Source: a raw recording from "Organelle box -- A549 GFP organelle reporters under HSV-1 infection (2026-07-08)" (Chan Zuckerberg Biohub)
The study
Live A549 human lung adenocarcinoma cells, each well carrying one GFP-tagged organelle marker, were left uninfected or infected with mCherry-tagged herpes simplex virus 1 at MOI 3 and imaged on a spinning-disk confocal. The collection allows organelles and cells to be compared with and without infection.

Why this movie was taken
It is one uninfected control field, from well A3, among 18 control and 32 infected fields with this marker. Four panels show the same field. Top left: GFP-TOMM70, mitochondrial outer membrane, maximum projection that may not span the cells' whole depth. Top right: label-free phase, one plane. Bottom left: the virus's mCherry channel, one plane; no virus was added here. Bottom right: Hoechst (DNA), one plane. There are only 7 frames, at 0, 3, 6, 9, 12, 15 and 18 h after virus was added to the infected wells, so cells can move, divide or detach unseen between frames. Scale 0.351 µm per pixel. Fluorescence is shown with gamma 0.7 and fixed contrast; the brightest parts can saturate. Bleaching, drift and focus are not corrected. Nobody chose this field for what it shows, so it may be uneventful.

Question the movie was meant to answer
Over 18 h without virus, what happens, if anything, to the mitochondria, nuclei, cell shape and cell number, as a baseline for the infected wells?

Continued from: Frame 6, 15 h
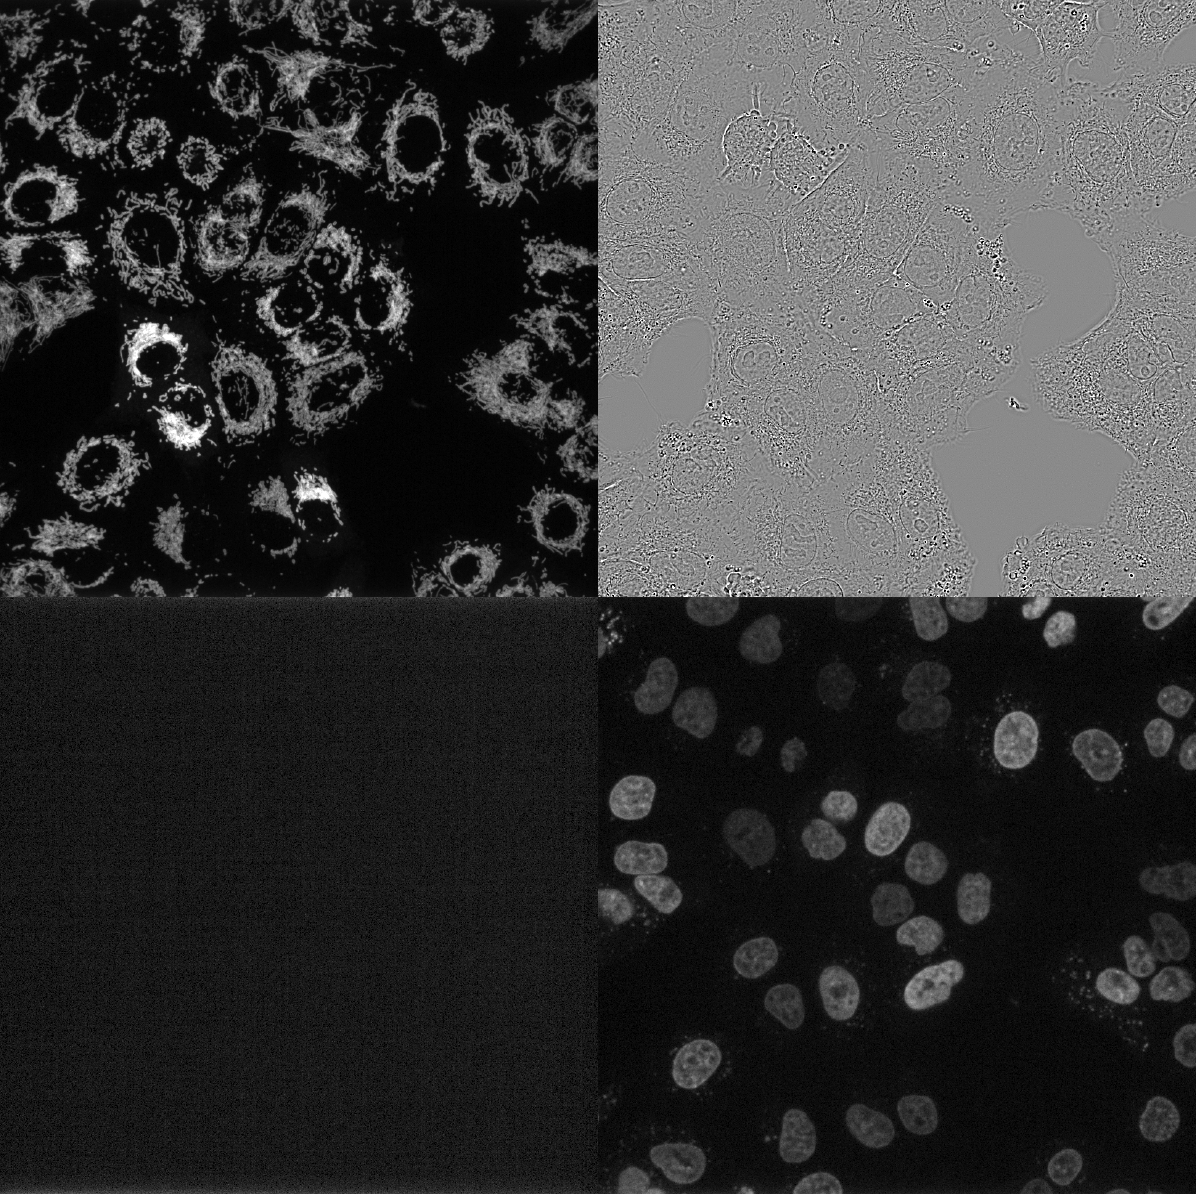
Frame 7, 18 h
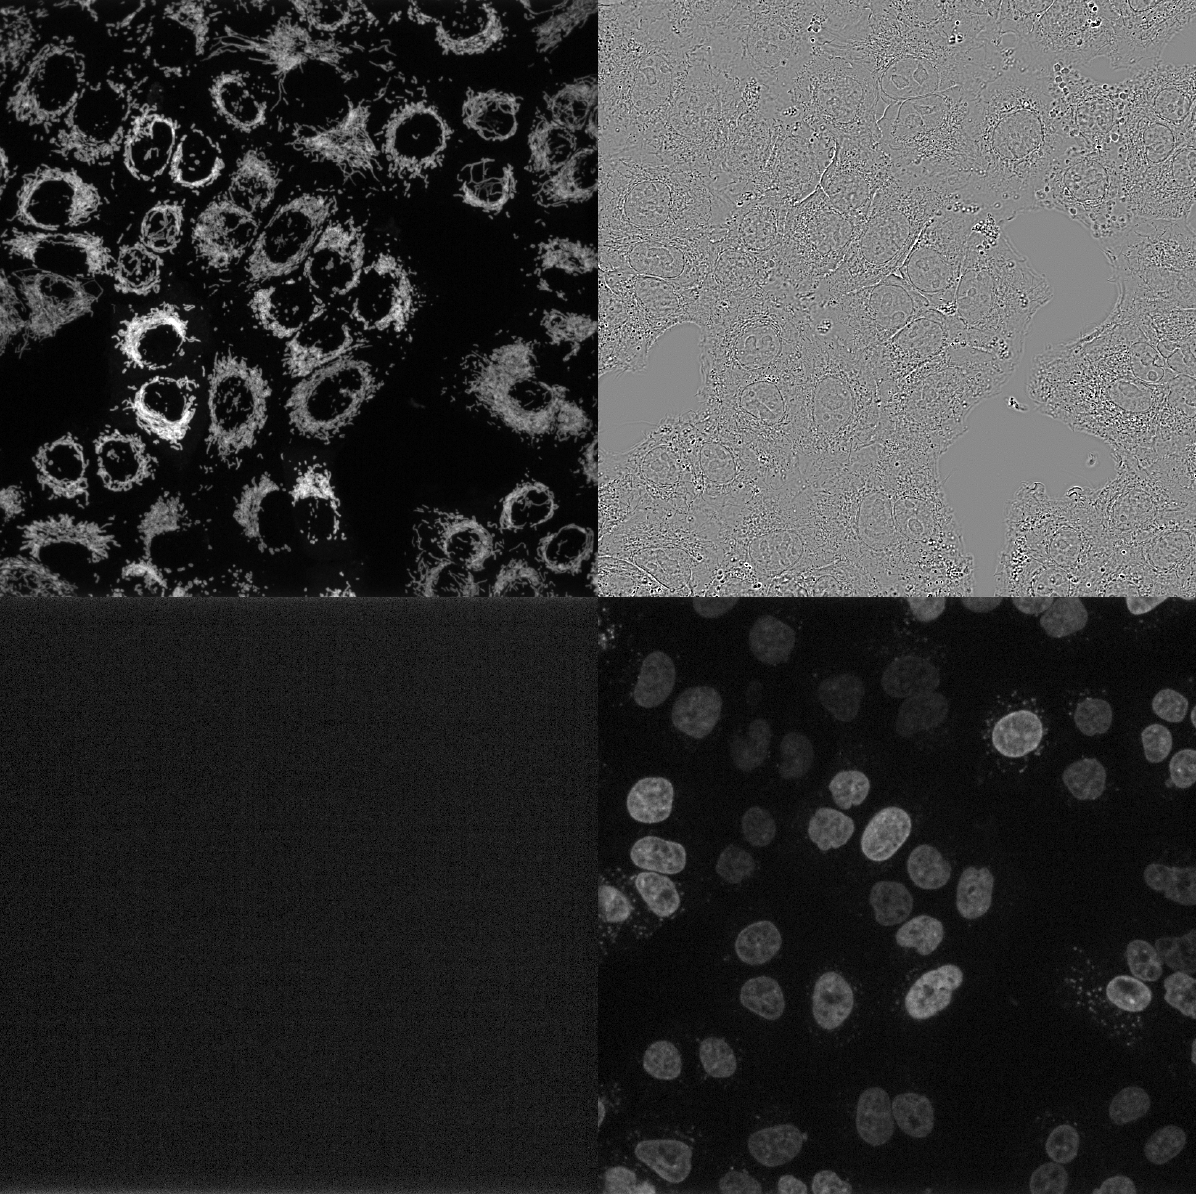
Division continues to drive growth: at least four large nuclei present at 15 h, all in separate cells, have each been replaced by two smaller interphase nuclei 15–23 µm apart. Mitosis and respreading therefore fit within 3 h, and the daughters already have tubular mitochondria, some long and curving over the nucleus. One mother was weakly stained, and both its daughters are dim too, consistent with inherited dye handling. The dim daughters from 15 h have flattened, their nuclei have enlarged and threads now surround them. A faint Hoechst-positive body near them, 6 by 9 µm, granular and hazy with GFP, resembles a granular body seen there from 3 to 12 h, so it is more likely a cell fragment than a micronucleus from this division.

Several cells with shortened mitochondria at 15 h have since divided, so some of that shortening was probably premitotic rather than stress. Others, including the four-cell cluster, keep short pieces without dividing. The inner daughter of the lower-edge migrant retains its cap.

Nuclei have risen from about 35 to about 60, partly through border crossings, and open substrate has shrunk from about 25% of the field to 8%, though gaps remain. With no evident death or general network collapse, the baseline is proliferation, migration and transient mitochondrial remodelling.

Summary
A549 cells grow as a sheet by migrating and dividing, and their mitochondria are rearranged as cell shape changes. At 0 h the cells were spread and all nuclei looked interphase-like; from 0 to 3 h they mainly moved and respread. From 6 h on, divisions recurred in every interval. Cells rounded up with condensed chromosomes (6, 9 and 12 h), and the rounded cells seen at metaphase had mitochondria in short pieces, consistent with the Drp1-driven fission known from mitosis elsewhere (PMC7998912). A GFP-bright cell in telophase at 9 h instead had threads, so fragmentation was incomplete or quickly reversed. The other GFP-bright cell, the migrant, very probably divided between 9 and 12 h. Both daughters received mitochondria where both could be seen, flattened and usually rebuilt tubules by the next frame. By 18 h at least four more large nuclei had been replaced by pairs. Some interphase cells had shorter mitochondria at 15 h; several then divided, but others did not, so part of that shortening remains unexplained.

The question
Without virus, nuclei in the field rose from about 35 to about 60, partly by border crossings, and open substrate shrank from about 25% to 8% of the field, though gaps remained. A second field of the same well also filled in. Nuclei and cell shape changed mainly through division, migration and respreading. Mitochondria fragmented in mitotic cells, but networks did not collapse generally. No death was evident, and the viral channel stayed at background. The movie answers the question partly: growth is clear from 0 against 18 h, and mitosis from 6, 9, 12 and 15 h. Three-hour gaps could hide detachment or brief changes, TOMM70 reports shape rather than function, and one field without its infected counterparts shows neither variation nor viral effect.

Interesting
1. Weak Hoechst staining persisted in particular cells, and two dim mothers, probably three, gave dim daughters (15 and 18 h). It was not fixed: one dim cell reached typical brightness by 12 h and its probable daughters were dim again at 15 h, while typical nuclear staining in the field fell by more than half over 18 h. A dye-efflux state, perhaps ABCG2, is plausible, since sorted A549 cells that exclude Hoechst have more ABCG2 (PMC6000669). I am fairly sure of the pattern, less of the cause or of heritability. Test: add an ABCG2 inhibitor, and measure DNA content after fixation.

2. Some nuclei are surrounded by Hoechst-positive specks, present from 0 h and conspicuous around two cells at 18 h; another uninfected field of this well has them too. They could be dye trapped in lysosomes, mitochondrial nucleoids, DNA debris or mycoplasma. The specks are clear; their identity is unknown. Test: co-stain lysosomes and mitochondrial DNA, and run mycoplasma PCR.

3. The GFP-bright migrant had a one-sided mitochondrial cap, and after its probable division the inner daughter kept one through 18 h while barely moving. The other GFP-bright cell's daughters had caps facing away from each other at 15 h. Caps could follow centrosome position, the axis of the last division or high TOMM70 expression. I am moderately sure of the pattern, but few cells show it. Test: label centrosomes, vary GFP-TOMM70 level, and compare with an untagged mitochondrial dye.

